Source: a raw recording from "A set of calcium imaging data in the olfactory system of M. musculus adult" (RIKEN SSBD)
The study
Two-photon GCaMP imaging in living adult mice of sensory neuron cell bodies, their axon terminals in olfactory bulb glomeruli, and mitral/tufted (M/T) cells. The collection compares activity during nasal airflow and during odors at several dilutions.

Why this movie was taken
It is one full-field recording from an odor series. The mouse is tracheotomized and artificially sniffed (one cycle per 0.6 s, inferred). GCaMP3 reports calcium in M/T cells (dendrites in glomeruli, inferred). The odor is ethyl hexanoate 1:100 (dilution from the file name). Stimulus times are not recorded; onset near 55 s is inferred from signal timing in sampled trials; the end is unknown. Both panels show the same 509 x 509 µm field. Left: fluorescence. Right: dF/F against 48-53 s (black no change, red to white increase, blue to cyan decrease), blurred 4 µm, offset not subtracted. 88 frames, 0.429 s apart, 3-frame running mean, cover 39.9-77.3 s of 81 s. There is no motion or bleaching correction; single sniffs are not resolved, and fast flicker may be aliasing.

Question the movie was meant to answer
Does M/T cell fluorescence change around the inferred odor time, and if so where, in which direction and for how long?

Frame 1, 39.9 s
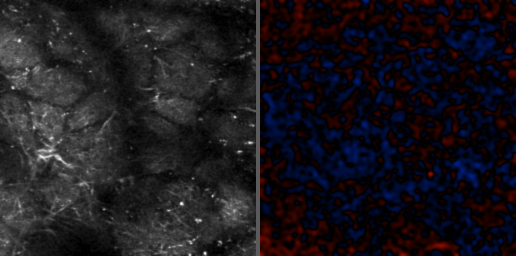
The mitral and tufted cells here are the output neurons of the olfactory bulb, and they appear to be idling before the odor. GCaMP3 fills their apical dendrites, whose fine branches form hazy, rounded territories tens of micrometres or more across. These are probably glomeruli, separated by dim gaps that would hold periglomerular cells and vessels. The brighter fibres crossing or entering them are probably thicker dendritic trunks.

In the mouse, each glomerulus collects axons from sensory neurons expressing one odorant receptor. Their glutamate excites the M/T tufts, and calcium entering through receptors and voltage-gated channels brightens GCaMP3. Periglomerular and granule interneurons inhibit M/T cells, so an odor can excite some glomerular outputs and suppress others. Airflow alone can also drive the nose mechanically, so artificial sniffing probably sustains some baseline firing. Ethyl hexanoate, a fruity ester, will test which outputs depart from that baseline.

At 39.9 s, about 15 s before the inferred onset, the dF/F map shows only weak, mottled deviations. One patch of dendrites below the central-left glomeruli sits slightly under its later reference level, perhaps from slow spontaneous fluctuation or drift. No glomerulus is clearly activated as a unit, and a lone bright spot is too small to be a glomerular response.

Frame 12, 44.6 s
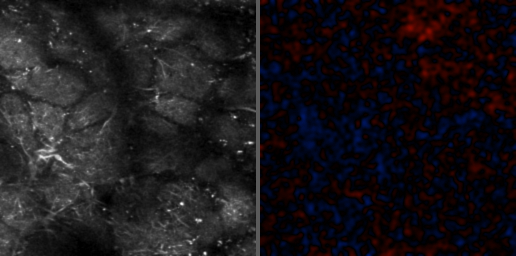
The M/T cells are still in their pre-odor state, but their resting activity is uneven: glomerulus-sized territories drift briefly above or below reference, each on its own schedule. Around 41.6 s the compact, bright glomerulus right of the central dim gap dips by about 6% while the dimmer neuropil just below it rises by about 4%, and both differences have largely gone by 42.5 s. The compact glomerulus dips again at 43.8–44.2 s and is back at reference by 44.6 s, when a territory near the top of the right-hand group is modestly raised. Two fainter territories farther right start low and recover within about 1 to 3 s.

Patches that match glomerular outlines suggest that tufts sharing a glomerulus fluctuate together. In other work, gap junctions and glutamate spillover synchronize such sister cells. The bright lower-right glomerulus differs: its faint ripple of about 2% repeats every 1.5 s, the period at which 0.6 s sniffs would appear at this frame rate, so nasal airflow probably drives it. An odor response should be larger or last longer than these weak swings.

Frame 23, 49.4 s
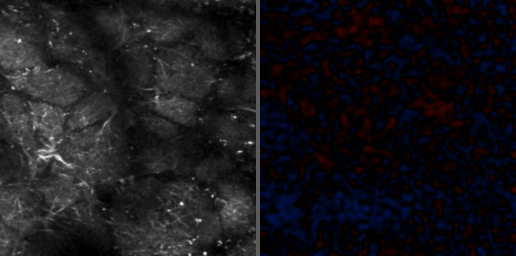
The M/T cells are still fluctuating around their resting state, with no sustained activation or suppression. The raised territory at the top of the right-hand group has largely faded by 45.5 s, when the compact glomerulus right of the dim gap rises instead. That glomerulus is near reference by 46.3 s, then weakly up again around 47.6 and 49.4 s. Since it also dipped earlier, its tufts probably share a fluctuating drive.

In the lower-left dendrites, a weak rise at 46.3–46.8 s gives way to a slight dip by 49.4 s, while a shallow dip crosses much of the upper field at 48.5 s. Changes spanning several glomeruli fit airflow input or common network drive better than odor tuning, though raster scanning across sniff phases or slight focus shifts could also create them.

From 48 s the cells are being compared with a window that includes these moments, so smaller deviations do not by themselves mean calmer activity.

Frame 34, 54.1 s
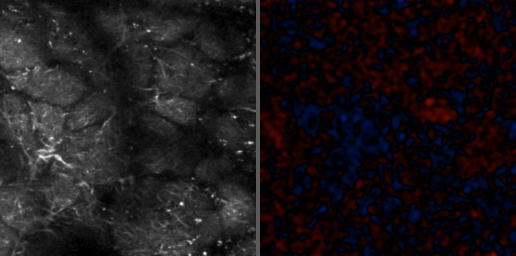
The M/T outputs are still wandering around their resting level, and no response clearly tied to odor has emerged. The compact glomerulus right of the dim gap makes the clearest swing: its rise is gone by 50.2 s, its dendrites dip by up to 6% at 51.9–52.4 s, and they climb about 6% above reference by 54.1 s. Having already moved both ways, its tufts are probably following a varying excitatory drive. These swings last several seconds, longer than the 1.5 s rhythm expected from sniffs sampled at this frame rate, so slow network or sensory-input fluctuation fits them better than sniff phase alone. This rise could also be an early odor effect, because the onset near 55 s is only inferred; persistence would help decide.

Other glomeruli keep different schedules. The larger one just above it rises at 53.2 s while the compact one is still slightly low. On the left, the broad territory beside the bright trunks goes from weakly raised at 51.9–52.4 s to slightly low at 54.1 s. The earlier lower-left dip had vanished by 50.2 s. Such small dips do not by themselves show odor-evoked inhibition.

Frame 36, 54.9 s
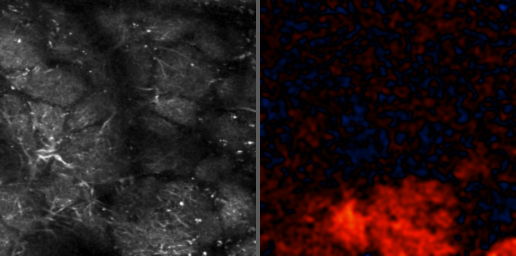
Ethyl hexanoate is probably now exciting a subset of glomerular outputs. Within about 0.4 s, calcium rises across the large lower glomerulus right of centre and the neuropil bordering it on the left, far beyond any earlier swing. A small area in the lower-right corner also brightens. The likely sequence is receptor activation in sensory neurons, glutamate release onto M/T tufts, then calcium entry, with tufted-cell recruitment perhaps sharpening the rise.

The strongest relative rise lies in dim, fibre-crossed neuropil, where low resting fluorescence can magnify dF/F. The neighbouring bright glomerulus at lower right stays near baseline, which supports glomerular selectivity over whole-field drift. The upper glomeruli's silence is less conclusive: if scanning runs downward, their rows may have been read before the odor acted.

The compact glomerulus right of the dim gap, raised through 54.5 s, has faded almost to reference, so its earlier rise looks like another baseline fluctuation rather than an early odor effect.

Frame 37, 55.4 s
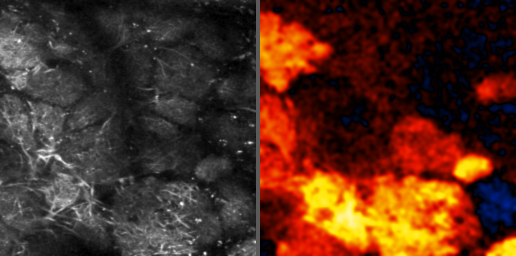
Ethyl hexanoate has probably now recruited a wider but still selective set of M/T outputs. The large lower glomerulus and the neuropil on its left keep climbing, while calcium rises in the upper-left glomerulus, the left-edge dendrites, a small oval glomerulus above the lower-right bright one, the dim territory beside it and a patch near the right edge. Different receptor affinities could explain the unequal amplitudes. Because the upper-left tufts join within one frame, their earlier silence probably reflected scan timing, blurred by the running mean, rather than a slower circuit.

Sharp borders support glomerular input: the glomerulus just below the upper-left responder barely changes, and the compact one right of the dim gap stays near reference.

The bright lower-right glomerulus falls about 10% below reference as a unit, amid excited neighbours, well beyond its baseline ripple. The same dip comes at the same moment in two companion recordings of this field, so it is locked to the stimulus rather than a spontaneous swing. Its tufts were probably being driven by airflow, and the odor may briefly remove that drive; in other work M/T suppression usually goes with reduced glutamate input (PMC8059884). Lateral inhibition through periglomerular, short-axon or granule cells remains possible.

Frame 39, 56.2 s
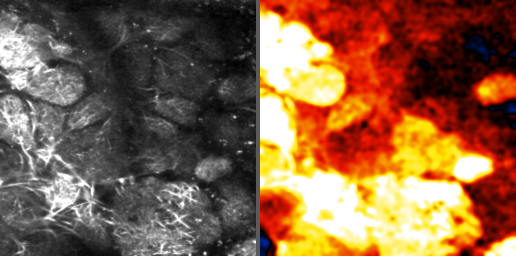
The M/T response to ethyl hexanoate is now spreading to slower glomerular outputs while most of the first ones keep climbing. The oval glomerulus just below the upper-left responder, nearly silent at 55.4 s, rises as a unit at 55.8 s and strongly by 56.2 s. The small striated glomerulus beside the dim gap joins clearly only at 56.2 s. These lags probably reflect lower-affinity receptors that need more odor or another sniff, though local circuits could also delay excitation.

Dendritic trunks among the lower-left glomeruli brighten too, which fits spikes invading the apical dendrites of strongly driven cells. The weaker, borderless rise across the dim gap may be scattered light from responders, magnified by low resting fluorescence.

The lower-right glomerulus stays about 12% low at 55.8 s but rises to about 15% above reference by 56.2 s, so a brief loss of drive or inhibition is overtaken by excitation. A small unit cut off by the lower-left corner goes the other way, dropping almost 10% below reference from 55.8 s beside strongly excited neuropil. Much of the upper right remains barely engaged, so recruitment is still selective.

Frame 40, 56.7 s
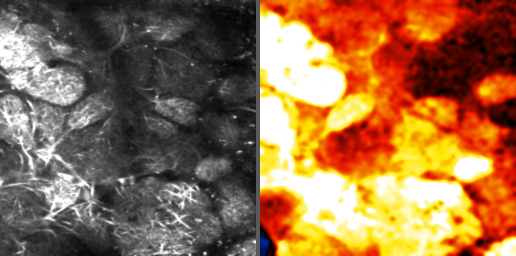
A second wave of M/T outputs is joining while the earliest responders already pass their peak. The compact glomerulus right of the dim gap, near 20% at 56.2 s, now rises as a unit to almost 60%. A glomerulus at the top of the right-hand group and a dim territory farther right also brighten, and the striated glomerulus climbs steeply. Much of the early lower neuropil is losing fluorescence, although it still exceeds the top of the dF/F scale in places, while the fibre-rich part of the large lower glomerulus holds steady. Calcium entry is therefore already waning in some strongly driven tufts, as adaptation of their sensory input or feedback inhibition could cause.

These staggered onsets probably reflect weaker receptor drive building over another sniff, or excitation overcoming local inhibition. The lower-right glomerulus, which dipped at 55.4–55.8 s, is now about 45% above reference, so any inhibition there was brief. The compact glomerulus now far exceeds its earlier swings of about 6%, but its duration is still unknown.

Narrow low strips still separate neighbouring responders, so scattered light cannot explain the whole pattern. The large dim upper-right territory still barely responds, and the lower-left corner unit stays suppressed.

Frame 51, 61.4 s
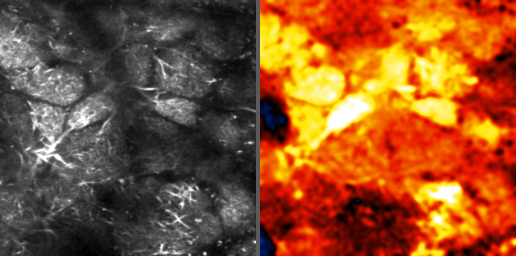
The M/T population is now handing activity from early glomeruli to late ones. The left-edge glomerulus, strongly excited at 56.7 s, collapses by 58.4 s, is near reference by 59.7 s and slips just below it by 61.4 s; the oval glomerulus above the lower-right bright one and much of the lower neuropil lose most of their signal over the same period. The upper-left pair decays more gradually. The lower-right glomerulus and the top unit of the right-hand group peak between 57.5 and 58 s, then decline. The compact and striated glomeruli stay strongly raised, confirming the compact one's response. The large upper-right territory proves late: its thick dendrites brighten by 58.4 s, then its finer tuft by 59.7 s, and its left neighbour climbs too.

Opposite changes in neighbouring glomeruli argue against bleaching or odor offset alone. Strongly driven sensory neurons may adapt or enter depolarization block, while interneurons restrain some outputs. Late rises could reflect drive that builds over repeated sniffs, as glutamate imaging shows in other bulbs (PMC8059884), or release from inhibition. Only the lower-left corner unit stays clearly suppressed throughout.

The "large lower glomerulus" was probably several units, because only its fibre-rich right part stays active.

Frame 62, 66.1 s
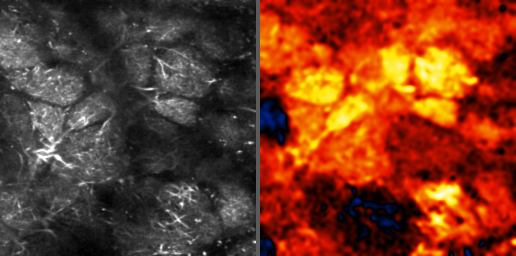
The M/T population is slowly winding down, but each glomerulus does so at its own rate. The striated glomerulus, the strongest responder at 61.4 s, loses signal steadily; the compact one fades less, and the upper of the upper-left pair falls faster than the oval one below it. The large upper-right territory holds its calcium and fills in more evenly, so it and its left neighbour now rank among the most active outputs. These declines last several seconds, longer than GCaMP3 decay alone should take, so firing is probably tapering rather than stopping.

The early-responding lower neuropil has sunk back to about its pre-odor level, with small patches only slightly lower, while the left-edge glomerulus is now 6–8% below reference as a unit. Early excitation followed by undershoot at the left edge fits adapted receptor input plus lingering interneuron inhibition, or afterhyperpolarization. The lower neuropil's shallow dip is too small to separate from bleaching, which cannot explain the sustained upper-right signal.

The dim territory below the compact glomerulus also fades, exposing a sharp edge with the steadier left-hand glomerulus, which supports separate inputs.

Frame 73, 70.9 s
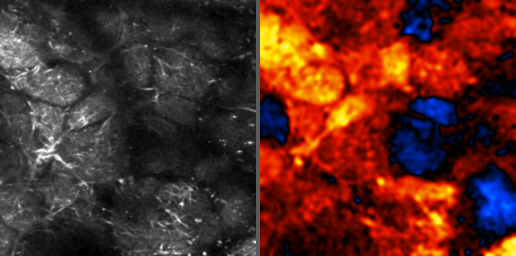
Several M/T outputs on the right abruptly lose their drive, after a brief revival. At 67.0–68.7 s the compact glomerulus, the far-right unit and the lower neuropil rise by 15–20%, followed by the striated glomerulus and the left neighbour of the upper-right territory. Between 68.3 and 69.1 s the lower-right glomerulus and the dim territory below the compact glomerulus drop under reference; the compact glomerulus follows by 70.0 s and the top unit of the right-hand group by 70.9 s. The large upper-right territory dims sharply but stays above reference. This sequence repeats at the same times in two companion recordings, so it is locked to the stimulus, probably to odor ending or weakening; falling odor could first relieve overdriven receptors, then remove excitation.

The outputs that fall below reference are among those that carried a sniff-like ripple before the odor, so they have probably also lost their baseline airflow-driven input; inhibition could deepen the drop.

The striated glomerulus fades after its revival, while the top-left glomerulus dips to 20% at 68.7 s, then climbs to about 70% by 70.9 s, and the lower-right corner also brightens. Release from inhibition or an off response could explain these rises. The left-edge glomerulus remains suppressed.

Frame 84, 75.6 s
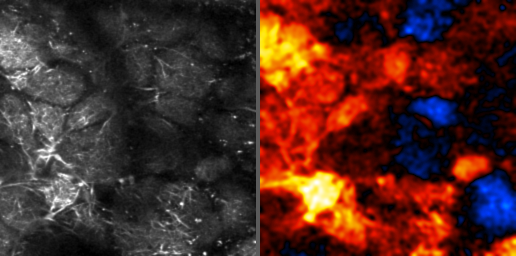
Several M/T outputs are becoming active well after the fast drop near 69 s, probably as a late off response. The glomerulus just below the bright trunks, only weakly raised at 70.9 s, climbs as a unit from 71.7 s and is the strongest responder by 73.9 s. Fibres running from it to the left edge, and neuropil on its lower right, follow by 75.6 s, which fits spikes invading connected dendrites.

The left-edge glomerulus passes back through reference at about 72.6 s and is nearly 30% above it by 75.6 s, while the small oval glomerulus above the lower-right bright one rises again. Both had responded early and then collapsed. If odor is clearing, their sensitive sensory neurons may be leaving depolarization block and firing again; release from interneuron inhibition is the main alternative.

The top-left glomerulus peaks near 73 s and then declines, while the striated, oval and upper-right outputs fade. The compact and lower-right glomeruli remain suppressed, and the ripple at the sniff-sampling period that they carried before the odor has vanished, although the oval and top-left glomeruli still show it. The mouse is therefore probably still being sniffed, so the suppressed outputs have lost their own sniff-driven activity rather than the whole nose losing airflow.

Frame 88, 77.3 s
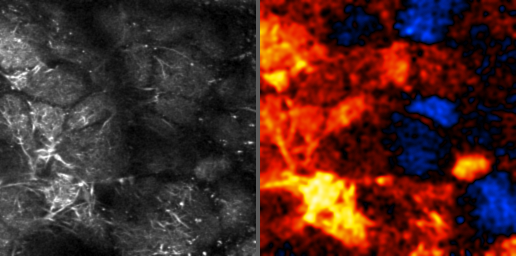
The M/T population is near the peak of its late activity without returning to its pre-odor state. The glomerulus below the bright trunks levels off and dims slightly by 77.3 s, while the neuropil on its lower right climbs to about 70% above reference and narrows the gap between them. This neighbour probably receives separate, slower input, although some of its signal may lie in dendrites of the same cells. The left-edge glomerulus, once suppressed, is now about 40% above reference.

The top-left glomerulus fades, and the oval one beneath it falls to about 20% above reference, so both are losing drive. The small oval glomerulus above the lower-right bright one strengthens a little, still consistent with recovering sensory input or released inhibition. The compact glomerulus and the top unit of the right-hand group stay about 20% below reference. The lower-right glomerulus begins to recover, from 28% below to about 21%, while the dim territory below the compact one remains only slightly low.

More than 20 s after the inferred onset, neighbouring outputs therefore still differ in sign. Loss of sniff-driven baseline activity probably holds some low, through weaker sensory input or lingering inhibition. Without a recorded odor end, the off response remains an inference.

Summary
Each olfactory bulb glomerulus receives sensory axons carrying one receptor type and passes their drive to mitral/tufted tufts, while interneurons and airflow adjust the output. From 39.9 to 54.5 s, GCaMP3 showed only weak, glomerulus-sized fluctuations. At 54.9 s calcium rose in the lower neuropil, and by 56.2 s strong excitation filled the upper-left pair, left-edge dendrites, lower neuropil and small oval glomerulus. The compact glomerulus joined at 56.7 s and the large upper-right territory by 58.4–59.7 s, while several early responders collapsed. By 66.1 s the left-edge glomerulus lay slightly below reference and part of the lower neuropil was back near it, as later responders stayed active. At 67.0–68.7 s several outputs briefly revived, then right-hand outputs dropped, some below reference by 70.0 s. From about 69 s other outputs rose, first the top-left glomerulus, then the one below the bright trunks, the small oval and the left edge. At 77.3 s excited and suppressed neighbours coexisted. Receptor affinity, sensory adaptation and loss of sniff-driven input probably shaped these sequences; lateral inhibition may contribute.

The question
Largely answered. M/T fluorescence clearly changes around the inferred odor time: 54.1 s is near baseline, whereas 54.9–56.2 s shows strong, widespread increases. Direction and duration depend on the glomerulus. Some early rises collapse within about 2–4 s; others last over 10 s. Decreases appear briefly in the lower-right glomerulus (about 12%, 55.4–55.8 s), in a unit at the lower-left corner (8–15%, from 55.8 s, easing by about 66 s), weakly at the left edge (up to 8%, about 61 to 72 s) and, from about 69 s, in the compact, lower-right and top right-hand glomeruli (about 20–30%), still present at 77.3 s. Two companion recordings of the same field repeat the main sequence at nearly the same times, including the lower-right dip and the change at 67–70 s, so these are tied to the stimulus protocol rather than spontaneous. Without recorded stimulus times or an odor-free trial, the movies cannot prove that odor rather than valve or airflow changes caused each step, place the odor's end, or show when recovery ends.

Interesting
1. Early responders fire twice, and those that collapse fastest return last. The top-left glomerulus decays slowly and peaks again near 73 s; the one below the bright trunks collapses faster and returns by 74–76 s; the left edge collapses fastest and is highest only near 77 s. Sensitive sensory neurons may fall silent through depolarization block, which strong stimuli can cause when cAMP buffering fails (PMC7198493), and recover as odor clears. The order repeats in companion trials; the cause is uncertain. Image sensory terminals across dilutions while recording odor concentration.

2. Late-excited outputs end suppressed and lose their sniff rhythm. The compact, lower-right and top right-hand glomeruli carry a 1.5 s ripple, as expected from 0.6 s sniffs sampled at this rate, before and during the response, but not after about 70 s, while the oval and top-left glomeruli keep it. Sniffing therefore probably continues, and these outputs have lost their own drive. I am fairly confident of the loss, less so whether receptor input or inhibition causes it. Image their sensory terminals and block local GABA receptors.

3. The compact glomerulus fluctuates as a unit before odor (about 6%, 41.6–54.1 s), mostly over several seconds, slower than its sniff ripple, and without matching timing in companion trials. Measured sideways motion is negligible, so sister-cell coupling or shared spontaneous input could explain it; confidence is moderate because focus shifts remain possible. Image faster, pause airflow and add a calcium-insensitive marker.

